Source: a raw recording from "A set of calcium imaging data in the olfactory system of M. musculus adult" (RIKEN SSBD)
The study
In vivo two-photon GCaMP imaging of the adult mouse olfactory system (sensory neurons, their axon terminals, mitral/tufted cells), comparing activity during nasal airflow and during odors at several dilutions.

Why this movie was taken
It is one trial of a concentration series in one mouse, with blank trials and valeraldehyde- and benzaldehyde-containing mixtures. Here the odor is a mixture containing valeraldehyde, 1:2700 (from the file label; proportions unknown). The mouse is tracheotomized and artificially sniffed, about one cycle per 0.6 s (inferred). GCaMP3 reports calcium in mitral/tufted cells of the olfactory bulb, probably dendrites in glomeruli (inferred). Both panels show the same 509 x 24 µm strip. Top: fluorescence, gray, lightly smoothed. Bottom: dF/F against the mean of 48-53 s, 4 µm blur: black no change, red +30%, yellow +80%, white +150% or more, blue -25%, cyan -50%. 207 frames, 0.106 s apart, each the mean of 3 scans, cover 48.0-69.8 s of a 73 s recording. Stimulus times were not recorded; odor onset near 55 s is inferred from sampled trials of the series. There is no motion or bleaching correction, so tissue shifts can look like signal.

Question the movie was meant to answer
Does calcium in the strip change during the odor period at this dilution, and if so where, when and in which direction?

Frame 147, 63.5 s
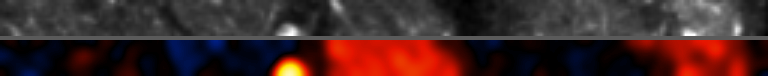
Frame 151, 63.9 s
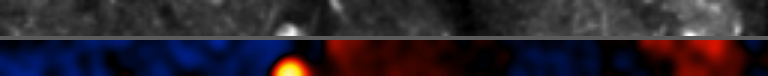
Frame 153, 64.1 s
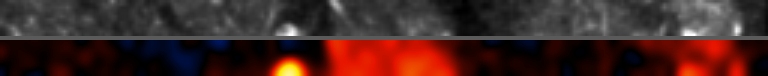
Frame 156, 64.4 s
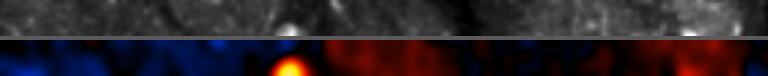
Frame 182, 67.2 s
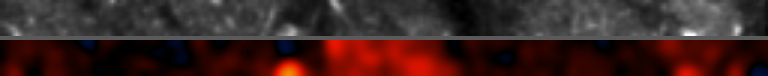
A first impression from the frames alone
A weakly odor-driven glomerulus becomes strongly sniff-locked after the strongest glomerulus falls silent. Seen: this territory peaks near 58% at 55.7 s and fades within a few sniffs. It drops about 11% below baseline near 62.0 s, then fires with every sniff from 62.3 s, at about 30% weakening to 18% by 69.5 s. The neighbouring, formerly strongest glomerulus stays at or slightly below baseline. From earlier notes: the same activity appears at 1:900 and 1:8100, but the blank stays below baseline here, so returning airflow alone is a weak explanation. Inference: candidates are release from inhibition by the strong glomerulus, a receptor off-response, or slow washout of one mixture component that this receptor prefers. The gradual weakening over about 7 s fits washout or a fading aftereffect.

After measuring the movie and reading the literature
After odor, one glomerulus follows airflow more strongly
After a valeraldehyde-containing odor ended, one patch of one mouse's olfactory bulb, which already pulsed with every artificial sniff, pulsed nearly twice as strongly for over seven seconds in 3 of 3 trials; in the two weaker-dose trials the pulses came at the sniff phase seen in air alone rather than the earlier phase seen during odor.

The tests that would settle the cause are missing: no odor, valve or sniff trace, no sensory-terminal imaging, no repeated blanks. What follows is one glomerular territory (X) in one mouse, one trial per condition.

Olfactory bulb glomeruli can pulse with nasal airflow without odor, and X does: 12.7% peak-to-peak at about 1.67 Hz before stimulation. During the mixture at 1:2700 X reaches 57%, then adapts to about 7% by 60 s. From 62.3 s it peaks near 30% at each sniff, falling to 17.5% by 69 s, while its strongly odor-driven neighbour G1 stays slightly below baseline. The first reader's numbers are right.

The wording needs two changes. X was already sniff-locked; its modulation grows to 22% on a mean raised by 17%. And the blank, too, drives X to 31% in the stimulus window and shows the same dip near 62 s, so the dip is largely a flow effect. The late gain is not: the blank ends at -7% with reduced modulation.

The late gain appears in 3 of 3 valeraldehyde trials and is larger at higher dose (11, 17, 28%). The stated link to G1 falling silent holds in 2 of 3: at 1:900 X is strongest while G1 is still at 18-28%.

Sniff phase is the most informative measurement. Odor advances X by 56 degrees at 1:2700 and 1:8100; afterwards X is at its air phase. Among cycles matched for mean level, 22 of 22 late cycles lie within 15 degrees of baseline and 11 of 11 odor cycles are 43-62 degrees early; the late rhythm is 1.8 times the baseline rhythm with no odor component. Benzaldehyde, where G1 remains active, keeps X 69 degrees early, and 1:900 starts 17 degrees early: lingering odor is recognisable in X.

One measurement speaks against a simple aftereffect. Region R, which also has a late bump, remains phase-advanced after offset in 3 of 3 valeraldehyde trials. Odor may therefore linger for some receptors at every dose. Also, benzaldehyde suppresses X most but yields little rebound. I put an OFF/rebound effect at 45% and component washout at 35%.

Averaging three scans and excerpting cannot create the effect: all windows and trials are treated alike, three sub-areas agree, and image shift is below 0.25 pixel.

The nearest paper opened, PMC13066794, already reports seconds-long OFF responses in mitral/tufted glomeruli and leaves mixtures and concentration untested. Airflow rhythms and odor phase shifts come from Iwata et al. 2017, known here only by citation. What may be new is the phase of the late response in 2 of 3 trials. The likely source paper could not be read.

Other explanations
1. Washout or retention of a component that X prefers (about 35% at 1:2700; likely contributes at 1:900). FOR: decline over 7 s; residual G1 activity at 1:900 and Bz 1:300; X 17 deg early at 1:900 then relaxing; R phase-advanced late in all three doses. AGAINST: X at air phase and G1 silent at 1:2700 and 1:8100. Not excluded: very dilute odor may not advance X's phase, or G1 may be adapted.
2. Release from inhibition by G1 specifically (about 10%). FOR: X restarts as G1 falls in 2 of 3 trials; X stays low while G1 is high in the Bz trial. AGAINST: 1:900; X and G1 rise together at odor onset.
3. Airflow or valve change alone (about 7%). FOR: the blank shows flow effects in X and L and the same dip. AGAINST: blank X ends low with reduced p2p. Caveat: a single blank, with 1.6 times brighter X baseline, taken earlier in the series.
4. Artefact of motion, averaging or rendering (about 3%). Three-scan averaging (0.106 s) attenuates a 0.6 s cycle only slightly and equally in all windows; a 56 deg phase step is about 0.09 s, below one frame, but is fitted over many asynchronously sampled cycles and agrees in three sub-areas and two trials. Decoding has limited precision and blur is 4 um; offset was not subtracted, which shrinks dF/F but cannot move phase. The excerpt ends at 69.8 s, so the end of the effect is not seen. No bleaching correction: bleaching would lower, not raise, X.

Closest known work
Nearest: PMC13066794 (opened): mouse M/T glomerular dendrites show seconds-long OFF responses anticorrelated with ON responses, including rebound excitation after suppression; release from inhibition suggested. Same: post-odor activity in some M/T glomeruli while driven ones fall silent. Differs: single odors at fixed concentration, awake mice; the authors say mixtures and concentration dependence are untested; text searches for 'sniff' and 'respirat' returned no phase analysis. Left as possibly new: the sniff phase of a late response, and a dose series (three doses, one trial each).
PMC12506969 (opened): cites Iwata 2017 for glomerulus-specific airflow oscillations, phase invariant to flow rate and shifted by odor. Same phase logic; no post-odor gain seen in the passages read.
PMC11908152 (opened): M/T glomeruli often non-monotonic with concentration through inhibition; fits X's weaker within-odor response at higher dose; no post-odor passage matched.
PMC6397952 (opened): some M/T cells signal concentration decrements; single-cell spikes.
PMC8059884 (opened): suppressive M/T responses usually mirrored in glutamate input, which disfavours lateral inhibition.
Patterson et al. 2013 'odor afterimage': reference only, not opened. PMC3578271: abstract only, juxtaglomerular offset coding.

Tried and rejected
Release by G1 as the specific cause: contradicted at 1:900. 'Newly sniff-locked': rejected. Dip near 62 s as inhibition: largely rejected, the blank dips equally. Amplitude setting phase: rejected by level-matched cycles. Clock drift mimicking phase: late drift in L and the blank is 7-22 deg, against about 60 deg between odor and late X. Motion or duplicate frames: none of consequence. Gray values for absolute amplitude: rejected, black-level subtraction inflates percentages. Vector decomposition in the blank: unusable, its two vectors are nearly parallel. A strip-wide return to air phase: rejected, R does not return.

